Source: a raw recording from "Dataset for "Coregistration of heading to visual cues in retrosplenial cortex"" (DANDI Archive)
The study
Awake mice are head-fixed under a two-photon microscope in a round, air-floated chamber with visual cues on its wall. Calcium activity is imaged in posterior dysgranular retrosplenial cortex, in local excitatory neurons or in incoming axons from the anterodorsal thalamus or higher visual areas, to study how heading and visual landmarks are aligned.

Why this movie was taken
It is one of several recordings of axons from higher visual areas AM/PM. Wild-type male mouse SKKS097 received AAV-Syn-GCaMP6s in AM/PM; brightening reports calcium rises from firing. Stray labelled cell bodies or dendrites may also show. A motor turns chamber wall and floor around the mouse; the wall pattern (stars and bars) repeats every 180 degrees. This is part of the first rotation block, lit according to the protocol. Left: fluorescence, fixed contrast. Right: dF/F against each pixel's 25th percentile in the clip, -24.6% (black) to +180.6% (white). 150 frames, 0 to 59.6 s, four raw frames averaged each (about 0.4 s); 1.82 µm per pixel. Heading starts at 262 degrees; full turns end at 20.4 and 40.7 s. Cue positions were not recorded. Sideways motion was corrected; focus shifts remain and can change the whole field. Timing assumes 10 raw frames/s (the file states about 20). The excerpt was not chosen for its content.

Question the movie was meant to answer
Does activity in these axons vary as the chamber turns, and if so, where in the field and at which headings?

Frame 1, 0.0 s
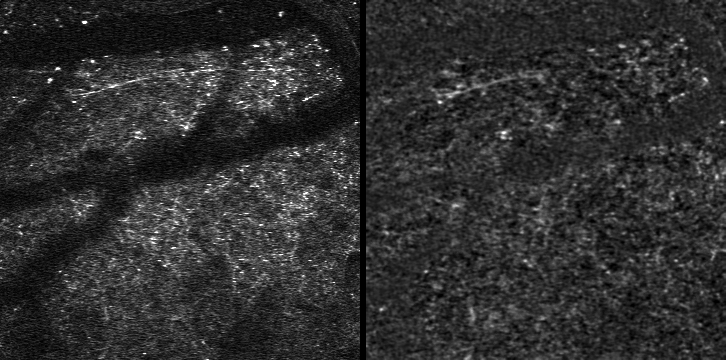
Axons from neurons in higher visual areas AM and PM fill this patch of retrosplenial cortex, carrying visual information to a region that relates landmarks to heading. Their terminals show as fine GCaMP6s-bearing puncta, probably boutons, scattered between unlabelled blood vessels, which cross the tissue as dark branching bands. When an axon fires, calcium enters through voltage-gated channels and GCaMP6s brightens. The sensor rises over a few hundred milliseconds and decays over a second or more, so it reports bursts better than single spikes.

Turning the chamber sweeps stars and bars past the mouse. If an axon follows visual features, it should respond at particular headings, perhaps twice per turn because the pattern repeats every 180 degrees; an arousal or movement signal need not keep to that spacing.

At 262 degrees the population is mostly near its baseline, with sparse activity. One long, thin process in the tissue between the two large vessels is moderately above its own baseline along much of its length, as expected if calcium rises throughout one neurite, though it could be a stray dendrite. A short segment and a few isolated puncta near the vessel margins are also raised. Whether these signals are rising or decaying, or tied to heading, cannot be judged yet.

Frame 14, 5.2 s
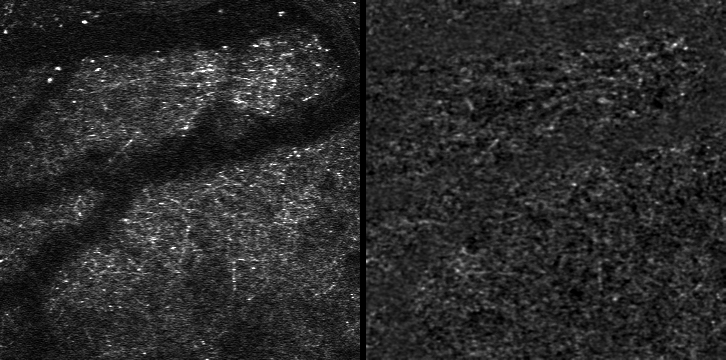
Activity passes between small groups of neurites as the chamber makes about a quarter turn, with no shared rise across the field. The long process was on the falling side of its signal: it fades over the first two seconds or so and is faint by 3.6 s, a pace consistent with GCaMP6s decay after firing stops. A branched segment at the vessel margin becomes distinct at 0.8 s and outlasts the neighbouring puncta, then drops at 2.8 s. The tissue blurs and shifts plane briefly at 2.8 to 3.2 s, so this loss is not a clean decay. Puncta at the far end of the tissue between the vessels are then most elevated around 4.4 s and weaken by 5.2 s. Boutons beside the lower vessel rise from 4.4 s, and at 5.2 s a thin oblique neurite beside that vessel lights up within one frame, both after the plane has settled, so calcium entry is the likelier cause.

Staggered timing would fit axons preferring different visual features, but one pass cannot show tuning. Recurrence after a half or full turn would favour visual or heading-linked drive.

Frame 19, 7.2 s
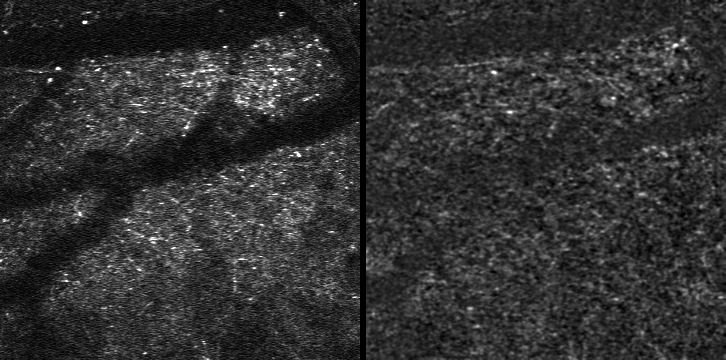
Small groups of neurites still take turns being active, and one thin oblique neurite beside the lower large vessel now gives the clearest sign of firing. It rose within 0.4 s at 5.2 s and stays raised through 7.2 s. The plane was steady when it rose, so spikes admitting calcium are the likeliest cause. A branched segment at the vessel margin is clearest at 5.6 to 6.0 s and then weakens, leaving a faint remnant at 7.2 s. Its connected shape and decline over about a second fit a brief burst in one arbor.

From 6.8 s the background lifts by about a tenth in both tissue areas, and even within the dark vessel, which argues for a small shift in depth or scattered light over a shared burst of input. By 7.2 s a long, thin process runs along the upper vessel margin, with a few strong puncta in the tissue below. These could be newly active axons and boutons, or structures entering focus. The chamber has turned only about 35 degrees since 5.2 s, so tuning remains untested.

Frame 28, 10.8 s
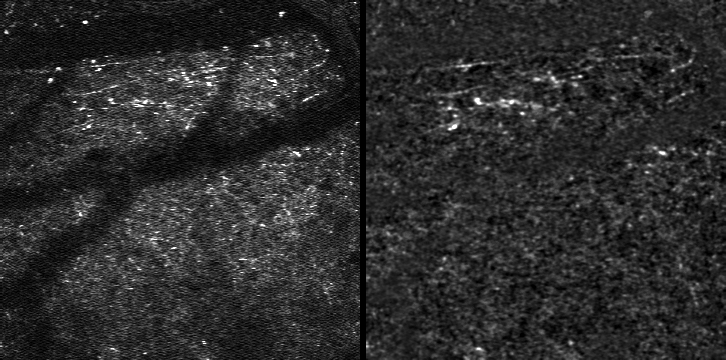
A subset of axons in the tissue between the two large vessels enters a longer-lasting active state, while most of the tissue beyond the lower vessel stays near baseline. By 8.0 s a row of puncta is clearly raised, and the same puncta hold or strengthen through 10.8 s. A short slanting row at the far end of this tissue and boutons at the far end of the lower vessel's margin rise at about the same time. A second cluster becomes prominent from 9.6 s and is strongest around 10.4 s. Nearly three seconds of elevation suggests repeated firing rather than one brief burst. The imaging plane is fairly steady from 7.6 s onward, so a focus shift is a poor explanation.

The long curved neurite that faded after 0 s becomes active again. It rises from 9.2 s, peaks near 10.0 s on the same course through the tissue, and is weaker by 10.8 s. The chamber has then turned about 185 degrees, so the mouse faces the same part of the repeating pattern as at the start. This is a first half-turn recurrence, as expected of an axon driven by the wall pattern, although one repeat could be chance.

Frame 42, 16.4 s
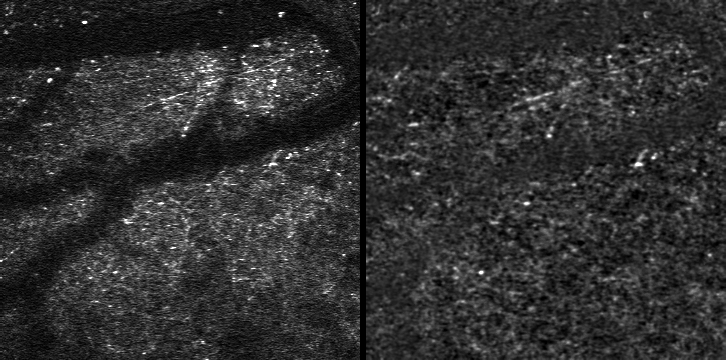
A single long neurite now dominates the tissue between the two large vessels, as the earlier active group of boutons goes quiet. The row of puncta dims after 12.4 s and is mostly gone by 13.6 s. The oblique process emerges in part at 12.8 s, is elevated along nearly its whole length at 13.6 and 14.4 s, then weakens to a central remnant by 16.4 s. A rise within about a second and a decay over two or more fit GCaMP6s following a spike burst that spread through one axon, though a stray dendrite would look similar. The plane is steady through the rise and most of the decline, and nearby tissue shows no comparable rise, so firing is much likelier than a focus shift.

The peak comes about 250 degrees into the turn. No such process was visible half a turn earlier, near 3.7 s, which weakens a simple 180-degree response. A branched arbor at the lower vessel's margin rises at 16.0 s and is raised at 16.4 s. The same spot brightened more weakly from 4.4 s to beyond 6 s, roughly half a turn before.

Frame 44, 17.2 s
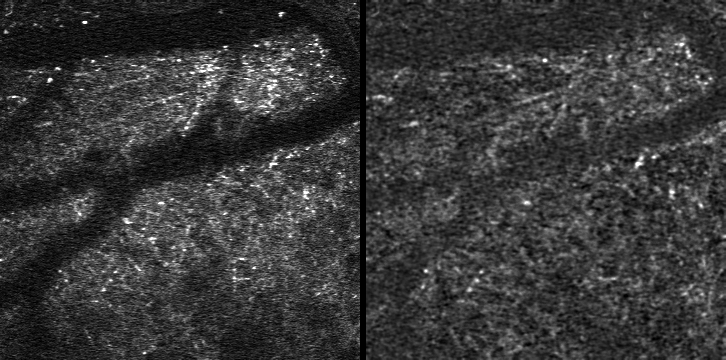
One small arbor stays active beside the lower large vessel while the oblique axon continues its decline. The branched segment remains elevated through 17.2 s, with its neighbouring punctum weakening. It had already risen by 16.0 s, before the plane moved, so calcium in one neurite is likely, through either continued firing or slow GCaMP6s decay. The oblique process fades to a faint line, although lost focus may hasten this.

The wider change from 16.8 s is probably tissue movement in depth. Raw fluorescence loses fine parallel neurites and gains puncta beyond the lower vessel, both tissue areas brighten with the vessel lumen itself, and dF/F now traces that vessel's edge, which synchronized firing would not explain. Newly raised boutons at the far end of the tissue between the vessels are therefore uncertain.

A smaller lift at 6.8 to 7.2 s came about half a turn before, but others near 3.2 and 12 s did not keep that spacing. The arbor rose ahead of the shift both times, so this movement does not explain its apparent recurrence.

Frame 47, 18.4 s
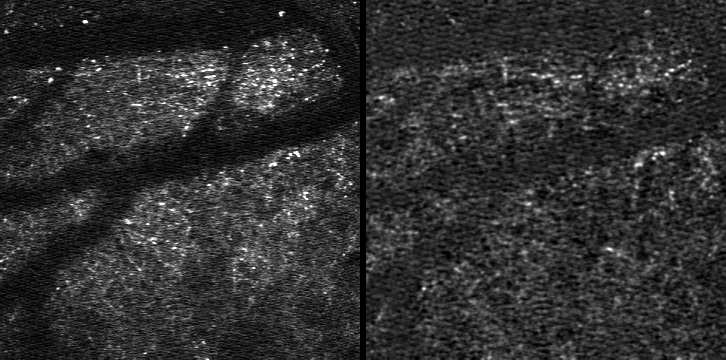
Boutons in the tissue between the large vessels become active as the oblique axon disappears into background. A beaded row near the upper vessel emerges at 18.0 s and persists at 18.4 s, joined by a second, slanting row at the far end. Their aligned puncta suggest boutons along one or a few axons sharing calcium entry. The tissue is returning from its shift in depth, so some far-end puncta may simply sharpen.

The arbor beside the lower vessel stays raised, and by 18.0 s puncta farther along the margin join it. Spikes cross such a distance within milliseconds, so slow conduction is not the reason. The newcomers are boutons at the spot that was raised at 8 to 13 s, so a separate axon has probably begun firing. The bright vessel edge seen at 17.2 s fades, supporting movement there.

The slanting far-end row lies where one rose at 8.4 s, about half a turn ago. Two bouton groups, on opposite sides of the lower vessel, therefore return together at the same phase of the wall pattern. That favours a visual or heading-linked drive, although two passes cannot settle it.

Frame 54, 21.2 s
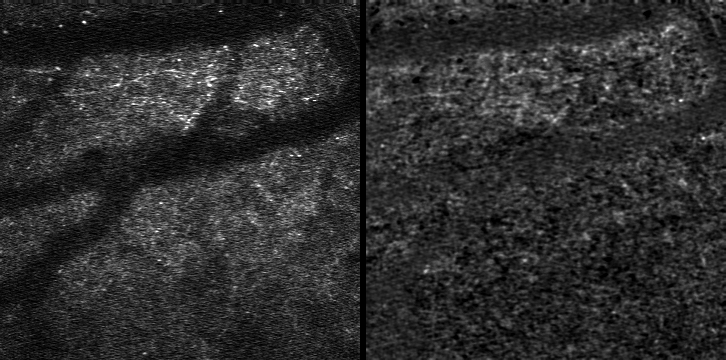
The curved neurite becomes active for a third time as the first full turn ends, while the row of boutons near the upper vessel quiets. The row is strongest around 18.8 s, weaker at 19.2 s and only faint by 20.4 s, a gradual decline consistent with calcium clearance and GCaMP6s decay. The curved neurite rises from 19.6 s, peaks near 20.4 s and is still raised at 20.8 s in both raw fluorescence and dF/F. It follows the same course as at 0 and 10.0 s, so it has now been active at the start, after half a turn and after a full turn. Such twice-per-turn activity is what a wall pattern repeating every 180 degrees should produce in an axon that follows it.

The arbor beside the lower vessel holds to 20.8 s, then drops sharply within 0.4 s, too fast for GCaMP6s decay alone. Many puncta beyond that vessel dim with it, while the tissue between the vessels brightens diffusely and blurs. An abrupt movement in depth best explains this split, so the 21.2 s pattern is poor evidence of firing.

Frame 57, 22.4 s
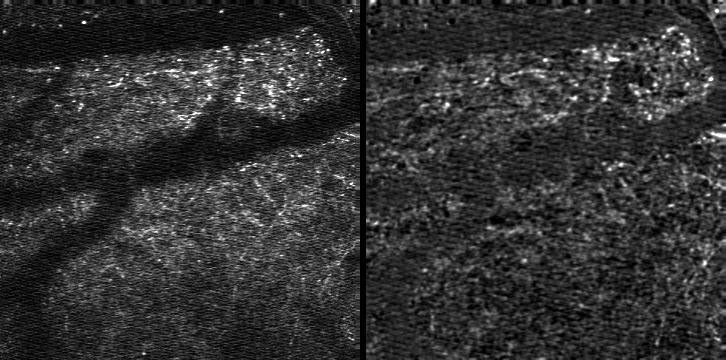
Many boutons at the far end of the tissue between the vessels sharpen together, more likely because the tissue has moved to a new depth than because their axons fire in synchrony. The blur of 21.2 s clears by 21.6 s, and the tissue stays at the new depth. Fine neurites appear beyond the lower vessel, and by 22.4 s raised puncta surround a patch below its own baseline. Uniform excitation would not explain that mixture, whereas a shifted plane or vessel shadow would.

Two structures could still reflect calcium entry. The curved neurite remains partly raised, but kinked segments not seen before now lie along its course, giving it a wavy look that is most distinct at 22.0 s. The new depth probably exposes neighbouring neurites there. A segment at the far end of the lower vessel's margin strengthens steadily from 21.2 to 22.4 s, which suits GCaMP6s accumulating signal during repeated firing, but it was not visible before the movement, so newly exposed tissue is at least as likely.

The chamber is only about 35 degrees into its second turn.

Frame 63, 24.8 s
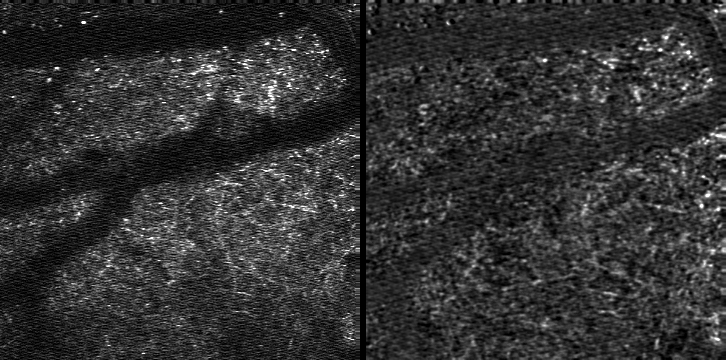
A few small neurites become active in sequence beyond and between the vessels, while the tissue stays at its new depth and many far-end boutons therefore remain above their usual baselines. The wavy neurite quiets in stages: its far half dims by 22.8 s, but a short kinked segment lasts to about 24.0 s, so it did not vanish all at once. Beyond the lower vessel, a small forked segment appears faintly at 23.6 s, peaks at 24.4 s and weakens at 24.8 s. Its shared rise across connected branches, while nearby tissue changes little, suggests spikes driving calcium into one arbor. A short process at the far end of the tissue between the vessels rises by 24.0 s and holds through 24.8 s.

Far-end puncta also peaked near 4.4 s, almost one turn earlier, making this a candidate heading-linked recurrence, although the different depth leaves identity unproven. At 24.8 s several parallel neurites sharpen beyond the lower vessel and puncta brighten along the tissue's far edge, which a small further movement could explain.

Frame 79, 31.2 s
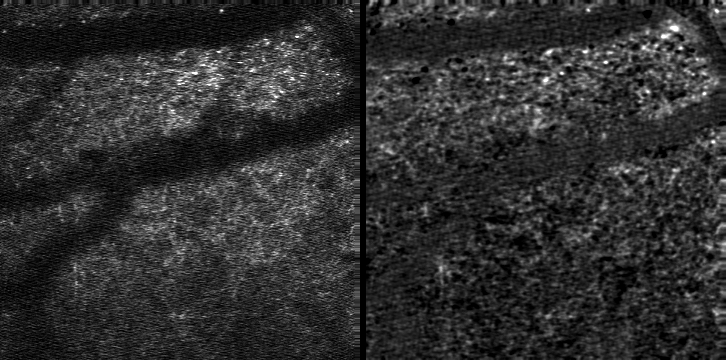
Two neurites active in the first turn become active again at matching headings, although the tissue is still at its shifted depth. The thin oblique neurite beside the lower vessel rises from 25.6 s, is strong at 26.4 to 28.0 s and fades by about 31 s. It runs where one lit up at 5.2 s, and the two onsets are a full turn apart to within a few degrees. That time course fits spikes admitting calcium along one axon, then slow GCaMP6s decay. The curved neurite between the vessels follows, rising to a weaker peak at 30.0 to 30.8 s, half a turn after 20.4 s. A punctum with a short process at the upper vessel's margin is raised by 29.2 s and persists at 30.0 s; it too was raised near 18.8 s, half a turn before.

Neurites peaking in order, each at its earlier phase of the wall pattern, are hard to produce by one back-and-forth movement in depth. Such movement does occur: by 31.2 s stable bright puncta have dropped below their baselines, fine neurites blur and background lifts diffusely between the vessels, which points to defocus rather than shared firing.

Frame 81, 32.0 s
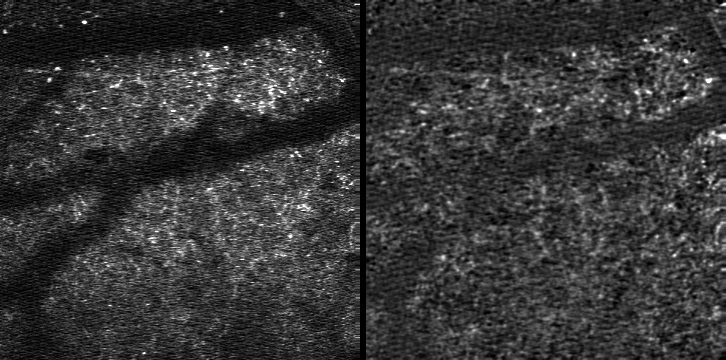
The tissue recovers from its brief deeper excursion, so boutons reappear without clear evidence that their axons fired. Stable puncta that had fallen below baseline at 31.2 s recover by 32.0 s, boutons sharpen on both sides of the lower vessel, and faint parallel neurites return beyond it. Recovery across so many separate axons within 0.8 s fits refocusing better than shared calcium entry. The plane is only back to the depth it has held since 21.2 s, not to its original one.

A thin oblique neurite in the tissue between the vessels is distinct only at 31.6 s. Its loss within 0.4 s is too fast for GCaMP6s decay, so the plane probably swept through it. Far-end boutons stay raised around a patch nearer baseline, as they were at 22.4, 24.8 and 30.4 s. This ring is how that tissue looks at the shifted depth, so it is neither a response that came back nor evidence that the movement follows the rotation.

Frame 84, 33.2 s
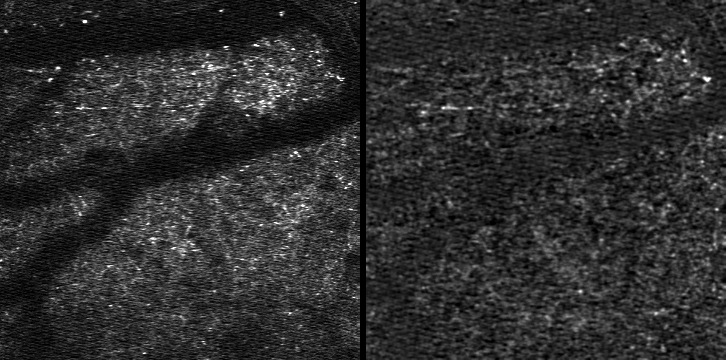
A beaded axon in the tissue between the large vessels becomes active as much of the field settles toward baseline. A few of its boutons are faintly raised from 32.0 s, an aligned row stands out in both raw fluorescence and dF/F at 32.8 s, and by 33.2 s the signal is strongest in a short stretch. A rise over about a second without brightening of its neighbours favours spikes admitting calcium into one or a few axons, though the tissue is sliding back toward its original depth at just this time, so refocusing could contribute.

A thin process along the upper vessel's margin is most evident at 32.4 s and fades by 32.8 s, more like a passing focal plane. The outlines at the far edge beyond the lower vessel also subside, consistent with continued refocusing. One far-end punctum stays raised throughout, possibly a repeatedly firing bouton.

The chamber is about 235 degrees into its second turn, where the oblique neurite began rising in the first. This row runs differently, so it is another axon; recurrence of the oblique one remains to be seen.

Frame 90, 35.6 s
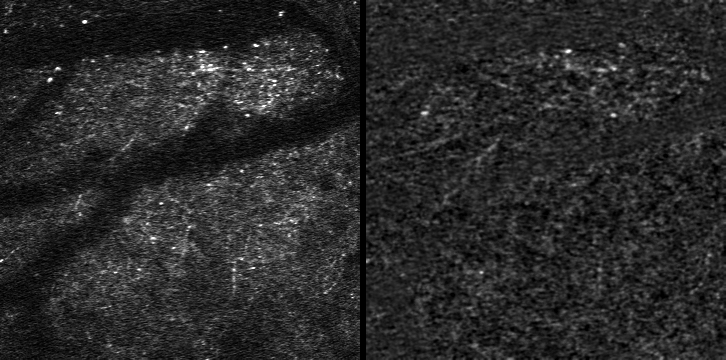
The beaded axon stays active for about two more seconds and then quiets, as the tissue completes its return to near its original depth. Its row is still raised at 33.6 to 34.8 s and largely gone by 35.2 s, so its signal outlasts the refocusing, which is nearly complete by 33.6 s; continued firing followed by calcium clearance is the simpler reading. One bouton at the row's end stays raised to 35.6 s. The far-end punctum fades by 34.0 s, while a group of boutons nearer the upper vessel is raised from 34.4 s.

The chamber passes 250 degrees into its second turn near 34.0 s, where the long oblique neurite peaked in the first, yet only faint, short oblique segments appear. That neurite's burst was therefore not reliably heading-locked, unless it is now out of plane.

The short oblique neurite beside the lower vessel lights up again by 35.6 s. Its earlier onsets, at 5.2 and 25.6 s, came one and a half turns and half a turn before. Parallel neurites also sharpen beyond that vessel, as they did about half a turn earlier at 24.8 s. The plane is steady now, so these repeats fit heading-linked firing better than movement.

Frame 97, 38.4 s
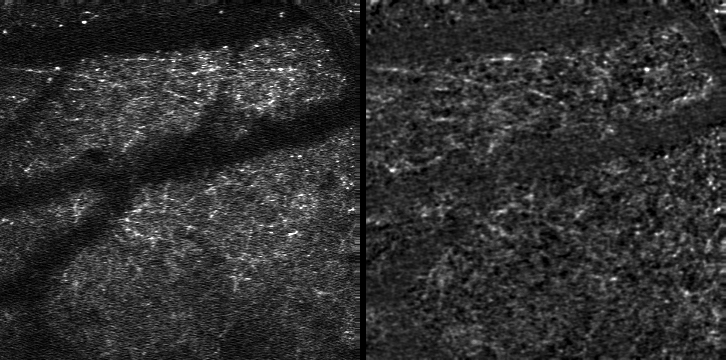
The short oblique neurite beside the lower vessel holds its third strong active episode. It is fully raised from 35.6 s through 37.6 s and still visible at 38.0 s, a plateau of about two seconds that suggests sustained firing. Strong episodes began at 5.2, 25.6 and 35.6 s, each within a few degrees of the same phase of the wall pattern; at the other matching pass, near 17.2 s, it was only weakly raised. An axon driven by the repeating pattern would behave this way. It is not the long oblique neurite of 13.6 s, which lies elsewhere in this tissue.

A straight beaded axon near the upper vessel becomes distinct from 36.8 s, and its far-end boutons are strongest at 37.6 to 38.0 s. The same stretch was raised more weakly near 7 and 26 s, so it may share this preference.

Paired boutons beyond the lower vessel are raised at 38.0 s but weaker in dF/F at 38.4 s, too fast for sensor decay. At 38.4 s the tissue jumps to the depth it held earlier, texture changes field-wide and a process appears along the upper vessel, so refocusing dominates.

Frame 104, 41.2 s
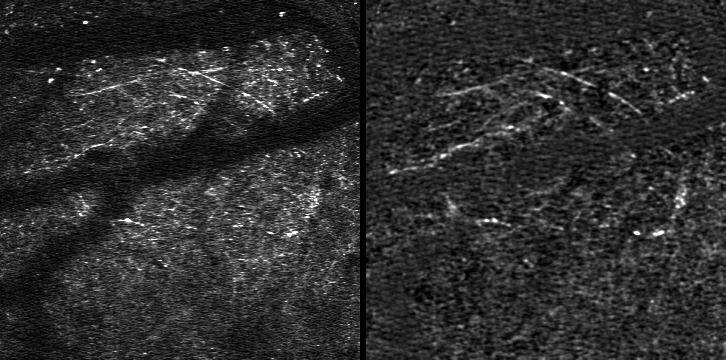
Several long neurites become active together in the tissue between the large vessels as the second turn ends, the strongest linear signals so far. One of them is the curved neurite of 0, 10.0, 20.4 and 30 s. It rises from 39.2 s and is strong at 41.2 s, the fifth episode at successive half turns, which makes its link to the wall pattern hard to dismiss.

The others are newcomers. A process along the lower vessel's margin and a short oblique one, both faintly raised at 38.4 s, strengthen through 41.2 s. A straight neurite, interrupted where a vessel branch crosses it, appears at 40.8 s and intensifies by 41.2 s, while boutons beyond the lower vessel rise too. This stepwise growth over about a second suits GCaMP6s tracking spike bursts in a few axons or one branching arbor, possibly a stray dendrite. The tissue left its usual depth at 38.4 s and was back by 40.4 s, so refocusing affects the first part of the rise but not the growth after it. The straight neurite did not stand out at the earlier half turns, so something besides the wall pattern, perhaps arousal or movement, probably recruits it.

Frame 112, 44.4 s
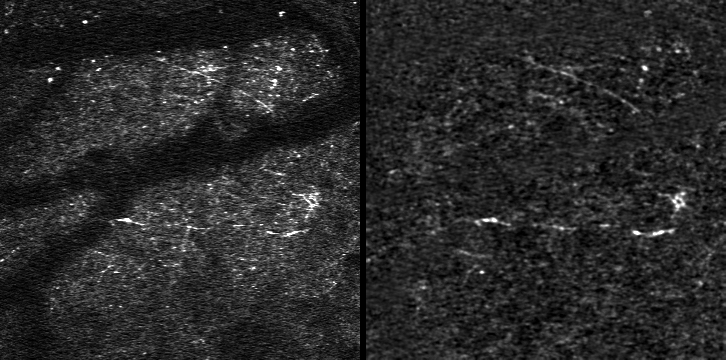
The axons in the tissue between the large vessels quiet at different rates while activity persists beyond the lower vessel. The straight neurite becomes continuous across the vessel branch by 41.6 s, is strongest near 42.4 s and remains faintly raised at 44.4 s. The process along the lower vessel's margin fades from 42.4 s and is almost gone by 44.0 s. These graded declines, while the imaging plane stays steady, fit GCaMP6s decay after firing better than defocus, and their different durations suggest separate axons.

Beyond the lower vessel, a beaded segment and a far-end arbor hold throughout, and further segments join between them from 42.4 s. Their alignment suggests one axon weaving through the plane with sustained calcium, though slight refocusing could expose the middle.

The curved neurite peaks at 41.6 s and fades by about 44 s, much as it did over the first 3.6 s at nearly these headings. The straight neurite has no such counterpart after the start or at the half turns since, so this burst adds axons to the repeating pattern rather than belonging to it.

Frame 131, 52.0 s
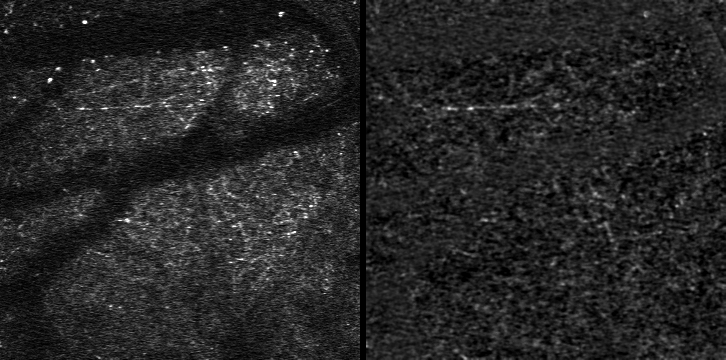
The axons active beyond the lower vessel wind down slowly, and the repeating sequence of neurites continues around them. The beaded segment and far-end arbor are still strong at 45.6 s, weaker at 46.8 s, reduced to a few boutons at 48.0 s and nearly gone by 50.8 s, apart from one bouton beside the vessel that stays bright. This graded decline suits firing that tapers off while terminals clear calcium. An oblique segment that meets the row at 48.0 s may be a branch of the same axon.

The straight neurite between the vessels is almost lost by 45.6 s. The short oblique neurite beside the lower vessel is raised again at 46.4 to 48 s, and the curved neurite at 50.0 to 51.6 s, each half a turn after its last episode. A straighter beaded axon then stands out at 52.0 s, about 210 degrees into the third turn. It runs on the course of the row of 32 to 34.8 s, which peaked 235 to 250 degrees into the second, so it recurs only loosely and was not seen at the half turn between. The plane is steady throughout, so movement in depth is an unlikely cause of these returns.

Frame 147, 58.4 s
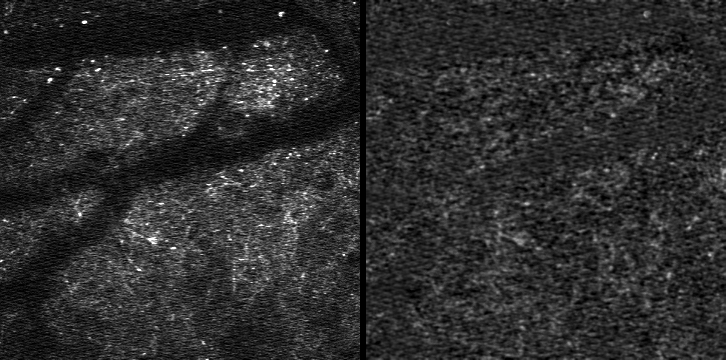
Activity moves from the beaded axon to boutons at the far end of the tissue between the vessels, then to two slender neurites. The beaded axon weakens from 52.8 s and is almost lost by 54.0 s, a decline that GCaMP6s decay could explain. Far-end puncta rise from 53.2 s and a cluster there is raised at 55.2 s; one bouton stays elevated through 57.2 s, the best candidate for repeated firing.

At 56.0 s a slanting process crosses this tissue, and the short oblique neurite beside the lower vessel lights up and stays raised to about 57.2 s. This is its fourth episode at successive half turns, after 25.6, 35.6 and 46.4 s, and the plane is steady, so heading-linked firing is the best explanation. The long neurite that peaked at 250 degrees in the first turn again fails to appear.

By 58.4 s a forked segment beyond the lower vessel is raised. It lies well away from the arbor of 16.4 to 20.8 s, so it is a different neurite. The background also lifts and texture changes slightly, so a small movement in depth may help reveal it.

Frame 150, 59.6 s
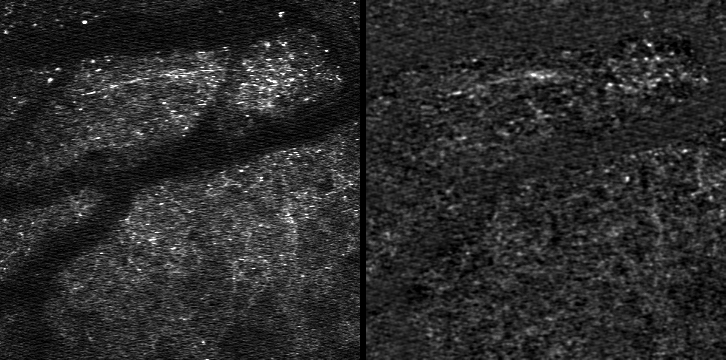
The curved neurite becomes active once more as the third turn nears its end. A short run of boutons near it is raised at 58.8 s and strengthens through 59.6 s, when the long, gently curved stretch joins it in both raw fluorescence and dF/F. This growth over about 0.8 s fits GCaMP6s following a spike burst. The curved course is that of 0, 10.0, 20.4, 30, 41 and 50.4 s, so the neurite has been active at every half turn of the clip, each time within about 20 degrees of the same phase of the wall pattern. It is the best-repeated candidate for activity locked to the pattern.

Far-end boutons also sharpen among patches below baseline, and the forked segment beyond the lower vessel is largely lost by 59.2 s, faster than GCaMP6s decay, so a small movement in depth accompanies the change. It is much smaller than the shift of 21.2 s, and large shifts have come at irregular times.

Activity therefore varies with heading in some of these axons, repeating twice per turn as the pattern does. Whether they follow the visual features themselves or something tied to them, such as eye movements, cannot be told here.

